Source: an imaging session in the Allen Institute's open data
# Four waves per flash: the visual cortex of a mouse that reports changes with its legs

A picture flashed for a quarter of a second set off four successive waves of activity in this patch of primary visual cortex (V1), carried by largely different neurons. The waves were distributed unevenly in depth. One of them shrank to less than a quarter of its size when the mouse stood still.

The mouse held a second surprise. It was supposed to lick when the picture changed, and by that standard it did poorly, catching 38% of changes during its working half hour. Yet it braked on its wheel for 91% of those it met while running, starting about 130 ms after the new picture appeared. V1 gave the same early change signal whether the animal stopped and licked, only stopped, or had given up on the task.

## The circuit and the experiment

V1 receives visual input from the thalamus chiefly in layer 4, which feeds layers 2/3 and, with them, the output cells of layer 5. Inhibitory interneurons shape these responses, and locomotion generally strengthens them.

In this six-month-old female, the calcium indicator jGCaMP8s was expressed without regard to neuron type and confined to cell bodies. Most recorded cells should therefore be excitatory, with unidentified interneurons among them. Eight planes, stacked in one column 400 µm wide at nominal depths of 51 to 268 µm, yielded 3,497 neurons. The depths are rough, and the planes listed at 161 and 165 µm were probably about 24 µm apart. Activity is given as percentage change in fluorescence. Each plane was imaged about 11 times a second, but thousands of flashes together resolve average timing to a few tens of milliseconds.

The mouse was at a late stage of training on a change-detection task. One of eight natural images appeared for 250 ms, followed by 500 ms of grey, and repeated until another replaced it. A prompt lick to the replacement, a "hit", earned water. The hour contained 280 changes and 175 omitted flashes, with five minutes of blank screen on either side. Below, "new" means different from the previous flash. All measurements come from this one session in one mouse.

## Neurons divide the flash cycle into four waves

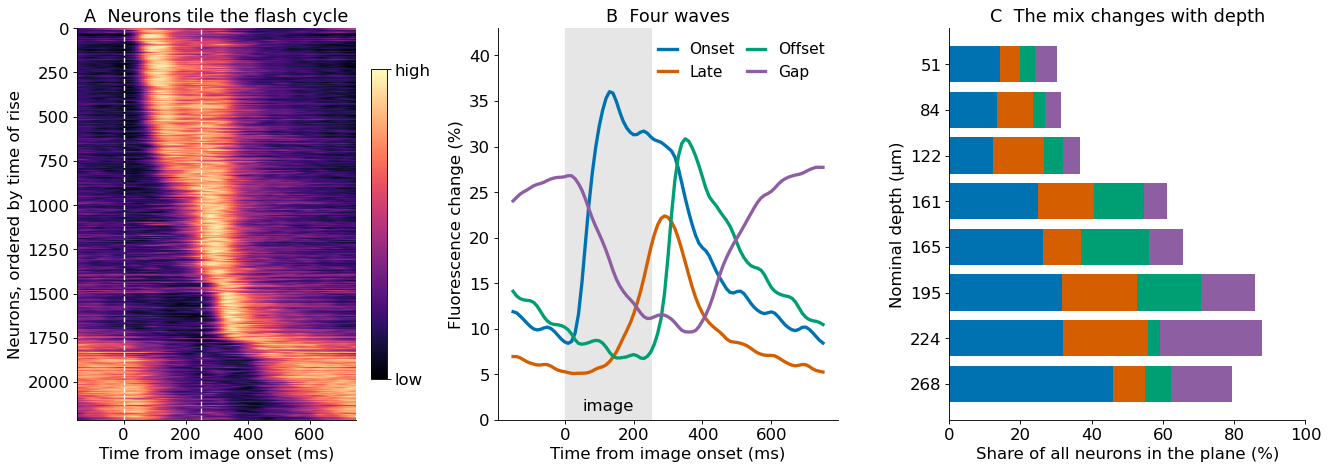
Of all neurons, 2,214 (63%) followed the flashes with a reproducible time course. None did so when flash times were scrambled. Ordered by the moment of their steepest rise for their best image, they covered the whole cycle (panel A) and fell into four groups (panel B).

Onset cells, 41% of responders, rose about 70 ms after the image appeared. Late cells, 24%, stayed quiet through that first volley and rose fastest at about 230 ms. They began climbing while the image was still on, so its disappearance was not their trigger. Offset cells, 16%, rose sharply at 310 ms, which is 60 ms after the image vanished. Gap cells, 20%, fell during the image and climbed during the grey, fastest at about 470 ms. Most responders thus did something other than fire promptly to the picture.

The groups are tendencies rather than fixed types. Cells kept their group across independent halves of the trials 80% of the time. They kept it for their second most effective image only 56% of the time, against about 30% by chance. Stray light from surrounding tissue did not create the groups, since 97% of assignments survived its full subtraction. Nor did the mouse's habit of running in time with the flashes, since all four waves outlasted it.

The later waves still described the picture. Late cells rose by 17% for their best image and about 4% for the others. Gap cells reached 29% after their best image and 9% after the others. The population identified the preceding image on 99% of trials at the very end of the grey interval, or 90% after discounting the slow decay of calcium. More than a second after the image had gone, during omissions, it was still right 51% of the time, against 13% by chance.

Onset and offset cells probably reflect fast input from the thalamus. A plausible source for the gap wave is rebound from image-specific inhibition, or an afterimage inherited from the retina. Either would give V1 a short record of the last picture without any dedicated memory circuit.

## The waves occupy different depths

Responsiveness rose steeply with depth (panel C above). In the upper three planes 34% of neurons followed the flashes, and in the lower three 85% did. Among the brightest third of cells the figures were 54% and 97%, so visibility alone does not explain the gradient. O'Herron and colleagues (2020, eNeuro) reported a similar near doubling from layer 2 to layer 4 with gratings.

Less expected was an abrupt change of tempo within the responsive zone. The plane at 165 µm was fast. Its onset cells rose at a median of 60 ms, the earliest in the column, and offset cells made up 29% of its responders. The plane at 224 µm was slow. Its onset cells rose at 100 ms, offset cells had dwindled to 4%, and gap cells had grown from 15% to 33%. The contrast in offset and gap cells held in all four quadrants of the field. At 268 µm the tissue was fast again, with 58% onset cells rising at 70 ms.

Cell bodies were small and crowded from 84 to 224 µm, 10 to 11 µm across, and larger and sparser at 268 µm, about 12 µm across. That last step resembles the passage from layer 4 into layer 5, although the nominal depths are too shallow for those layers, so the assignment is a guess. One possibility is that a sheet of prompt, thalamus-driven cells lies just above a sheet whose firing is governed more by slow inhibition and release.

## The late wave needs running

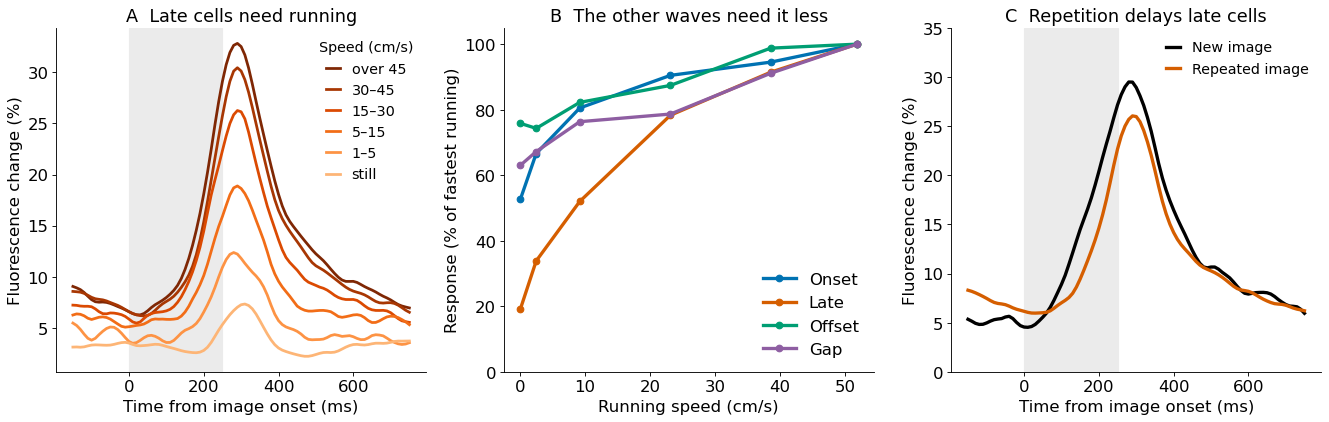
Late cells depended on locomotion far more than the other groups did. Their response grew steadily with speed, from 5% in the stationary mouse to about 26% at the fastest running (panels A and B). Even when cells were picked from equal numbers of still and running flashes, late cells kept only 23% of their running response at rest. Onset cells kept 59%, gap cells 74% and offset cells 77%. Nearly all rests came after the mouse had given up on the task, but the contrast was as strong within that period alone.

The dependence seems to concern the late part of the response in general. Within onset cells, the first rise kept 65% of its size at rest, while activity around 250 ms kept only 34%.

The switch was quick. Within about three seconds of a halt, the late wave was already as small as during longer rests. It also shrank during brief slowdowns while the mouse was working for water. Slow drowsiness is therefore an unlikely cause, though fast changes in arousal and eye movements were not measured. Shaking of the tissue would not produce a wave that prefers particular images, and the effect was unchanged away from the edges of the field, where movement matters most.

Repetition delayed the rise of this wave, while its peak stayed near 290 ms and fell only modestly (panel C). Together, late cells reached half their peak at 176 ms for a new image and 212 ms for a repeated one. After an omission, which gave them extra recovery time, they took 193 ms. The advance for new images was uneven, with a fifth of the cells supplying about two thirds of the extra early activity. It persisted when the mouse ran straight through the change. Onset cells responded less to repeats but no later, taking 69 and 68 ms.

Electrical recordings have shown that locomotion turns transient V1 responses into sustained ones (Horrocks and colleagues, 2024, Nature Communications). Here part of that sustained activity came from additional neurons that responded only weakly at rest. One possible mechanism is that the first volley recruits inhibition, and late cells escape it only when running adds excitation or weakens that inhibition. Input weakened by repetition would then take longer to break through.

## The change signal is the same for hits and misses

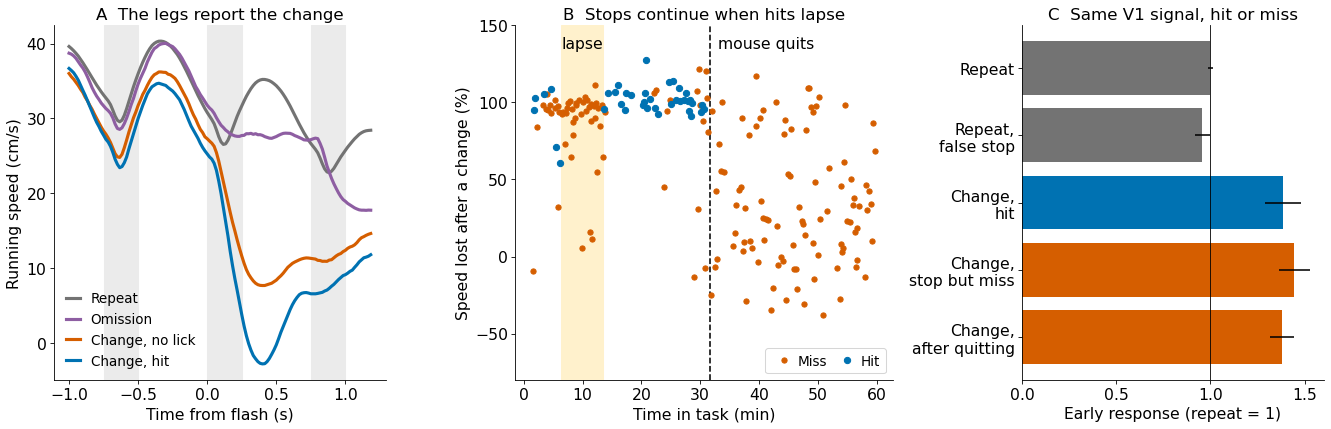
For the first 32 minutes the mouse ran in time with the display, its speed swinging by about 12 cm/s in each cycle (panel A). It slowed before each flash, accelerated if the image was a repeat, and braked hard if it was new. When a flash was omitted, it slowed on schedule and held that speed until the next image came.

Counting a loss of more than half its speed as a stop, the running mouse stopped for 94 of 103 changes and for only 12% of repeats. Speed on change trials diverged at about 130 ms, whereas rewarded licks came at a median of 570 ms. During one seven-minute lapse the mouse scored no hits on 36 changes, yet stopped for 32 of the 35 that it met while running (panel B). Most misses in the working period were evidently changes that it had detected. On 20 of the 55 misses with a stop it did lick, but too late.

Then the mouse quit. It scored 2 hits on the remaining 157 changes, and the rhythm in its running shrank to under 3 cm/s. Stops fell to 31% of changes, against 13% of repeats.

The early response of V1 took no notice (panel C). Between 40 and 130 ms, the neurons driven by an image responded about 1.4 times as strongly when it was new as when it was repeated. Other ways of allowing for leftover calcium give 1.25 to 1.8. The ratio was 1.39 on hits, 1.44 when the mouse stopped but missed, and 1.38 when it was running after having quit. Stimulus-specific adaptation, a weakening of recently used inputs, is the simplest explanation for a signal so indifferent to motivation.

The timing, though approximate, limits what could drive the stop. Offset and gap cells come too late. Onset cells are the best candidates within V1, although for a new image late cells had also reached about 30% of their peak by 130 ms. But two observations argue against a simple threshold on this patch of cortex. False stops to repeated images came with no enhancement, a ratio of 0.96. After the mouse quit, changes that did stop it evoked no larger responses than those that did not.

One image gave mixed evidence. The working mouse stopped for it on only 3 of 12 changes, against 91 of 91 for the other seven. It also recruited the fewest early neurons, 224 against 249 to 519, and had the weakest enhancement, about 1.1. However, the runner-up was nearly as weak and always stopped the mouse. The trigger may draw on other parts of V1, or on a subcortical route such as the superior colliculus.

## Little in V1 announces the lick

Once the mouse had stopped for a change, V1 gave no clear sign of whether it would go on to lick. On a scale where 0.5 is chance and 1 is perfect, the population separated 39 hits from 35 lickless stops at about 0.5 to 0.6 before, during and just after the image. It reached 0.71 only between 500 and 750 ms, when licking was beginning.

Licks to unchanged images were heralded mainly by the legs, with median speed falling from 32 to 6 cm/s beforehand. Against 70 matched slowdowns without a lick, no single neuron differed reliably from one second to 100 ms before contact. The whole population carried a weak hint, picking the lick in 60 to 74% of pairs, which posture could explain. At the lick itself 96 cells differed, but 44% of them lay in a rim of the field holding 15% of all cells, so tissue movement probably contributed. This patch thus held no strong precursor of the lick, though so few trials could hide a modest one.

## Omissions uncover cells that images hold down

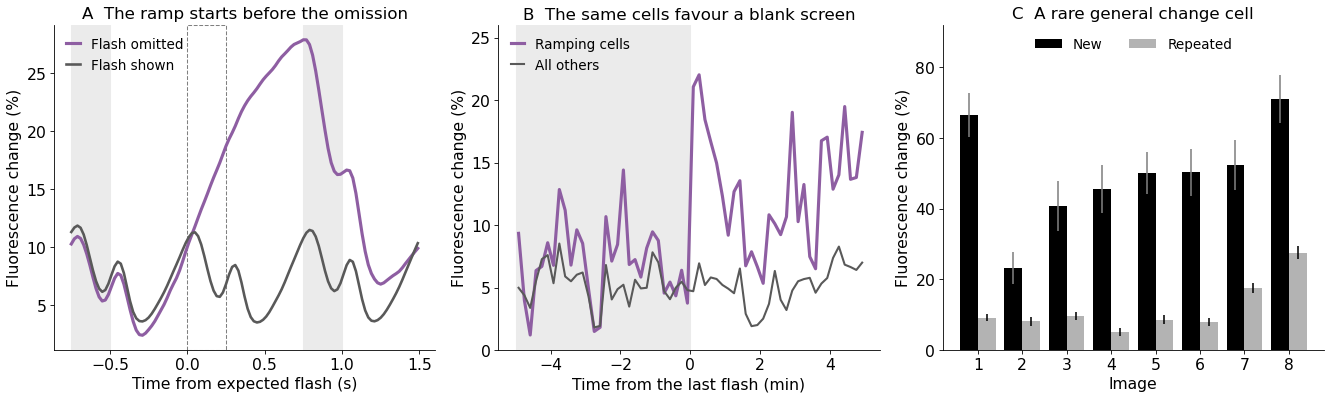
When a flash was omitted, 307 neurons (9%) climbed well above their usual level. They might seem to signal a broken expectation, but 91% were already rising before the image was due. The omission let that rise continue where an image would have cut it off (panel A).

The same cells favoured a blank screen (panel B). When the flashes ended, 89% were brighter in the following minute than in the preceding one, against 55% of other neurons. The mouse also ran twice as fast in that minute, but comparing only running periods still gave 80% against 42%. The preference was also clear before the day's first flash, when no rhythm had yet been set. The ramp depended little on effort. It measured 21% while the mouse worked, 18% when it ran after quitting and 16% when it stood still.

Release from suppression is thus the simplest account, in agreement with the uninterrupted ramps that Nitzan and Buzsáki (2025, Science Advances) found in spike recordings. One detail goes beyond it. Activity late in an omission, about 25%, exceeded the 13 to 14% seen on a steady blank screen, so a rebound or an expectation signal may add to it.

The ramping cells appear to be of two kinds. The 72 in the upper three planes fluctuated together on the blank screen, with a mean pairwise correlation of 0.15, about four times that of their neighbours. The 171 in the lower three planes were nearly independent, at 0.04. Interneurons expressing vasoactive intestinal peptide (VIP) are known to ramp between familiar images and through omissions (Garrett and colleagues, 2020, eLife). The coordinated upper group may be those cells, but nothing here identifies them.

## Preferences drift while the population message holds

Each neuron's ranking of the eight images changed modestly over the hour. Comparing running periods before and after the mouse quit, the median correlation between a responsive cell's two sets of preferences was 0.83, against 0.92 for interleaved trials. The best image stayed the same in 63% of cells, against 76% for interleaved trials. Outright switches were rare: of 1,105 cells with clear preferences in both periods, only 13 ended up with largely unrelated ones.

The change accumulated gradually, with no obvious step when the mouse quit. Neighbouring ten-minute periods correlated at about 0.8, and the first and last at 0.59. The slow plane at 224 µm was the least stable across the two periods, at 0.74, and the deepest plane among the most stable, at 0.89. The focus ended within 1.5 µm of where it began, so slow adaptation or a shift in gaze is a likelier cause than loss of focus.

The population as a whole was barely affected. A readout fitted to the working period named the image on 99.8% of later running flashes and 96% of stationary ones.

## A few unusual cells

Most neurons that favoured a change did so for only one or two images. Just 37, about 1%, did so for six or more, and fewer than half as many once activity before the flash was discounted. Random sets of repeats never produced a cell with more than three. The clearest general change cell lay at 224 µm (panel C of the last figure). It reached 50% for new images and 12% for repeats, and kept about four fifths of that response when the mouse ran on without braking. It also ramped through omissions, to about 25%, and the returning image added little to that. It may pool many inputs that each tire with use, but if so, one skipped flash does not restore them.

Another small set worked against the prevailing effect of locomotion. Eighteen neurons clearly fell with running speed, compared with 81 that clearly rose. One at 122 µm averaged 27% in the stationary mouse and near zero during running, and could serve as a local signal of stillness.

The most spectacular candidates were probably not real. Several cells lit up at hard stops whatever the image, as though they commanded the brake. But the strongest sat at the edge of the field or were abnormally bright, and are better explained by the brain shifting as the animal halted.

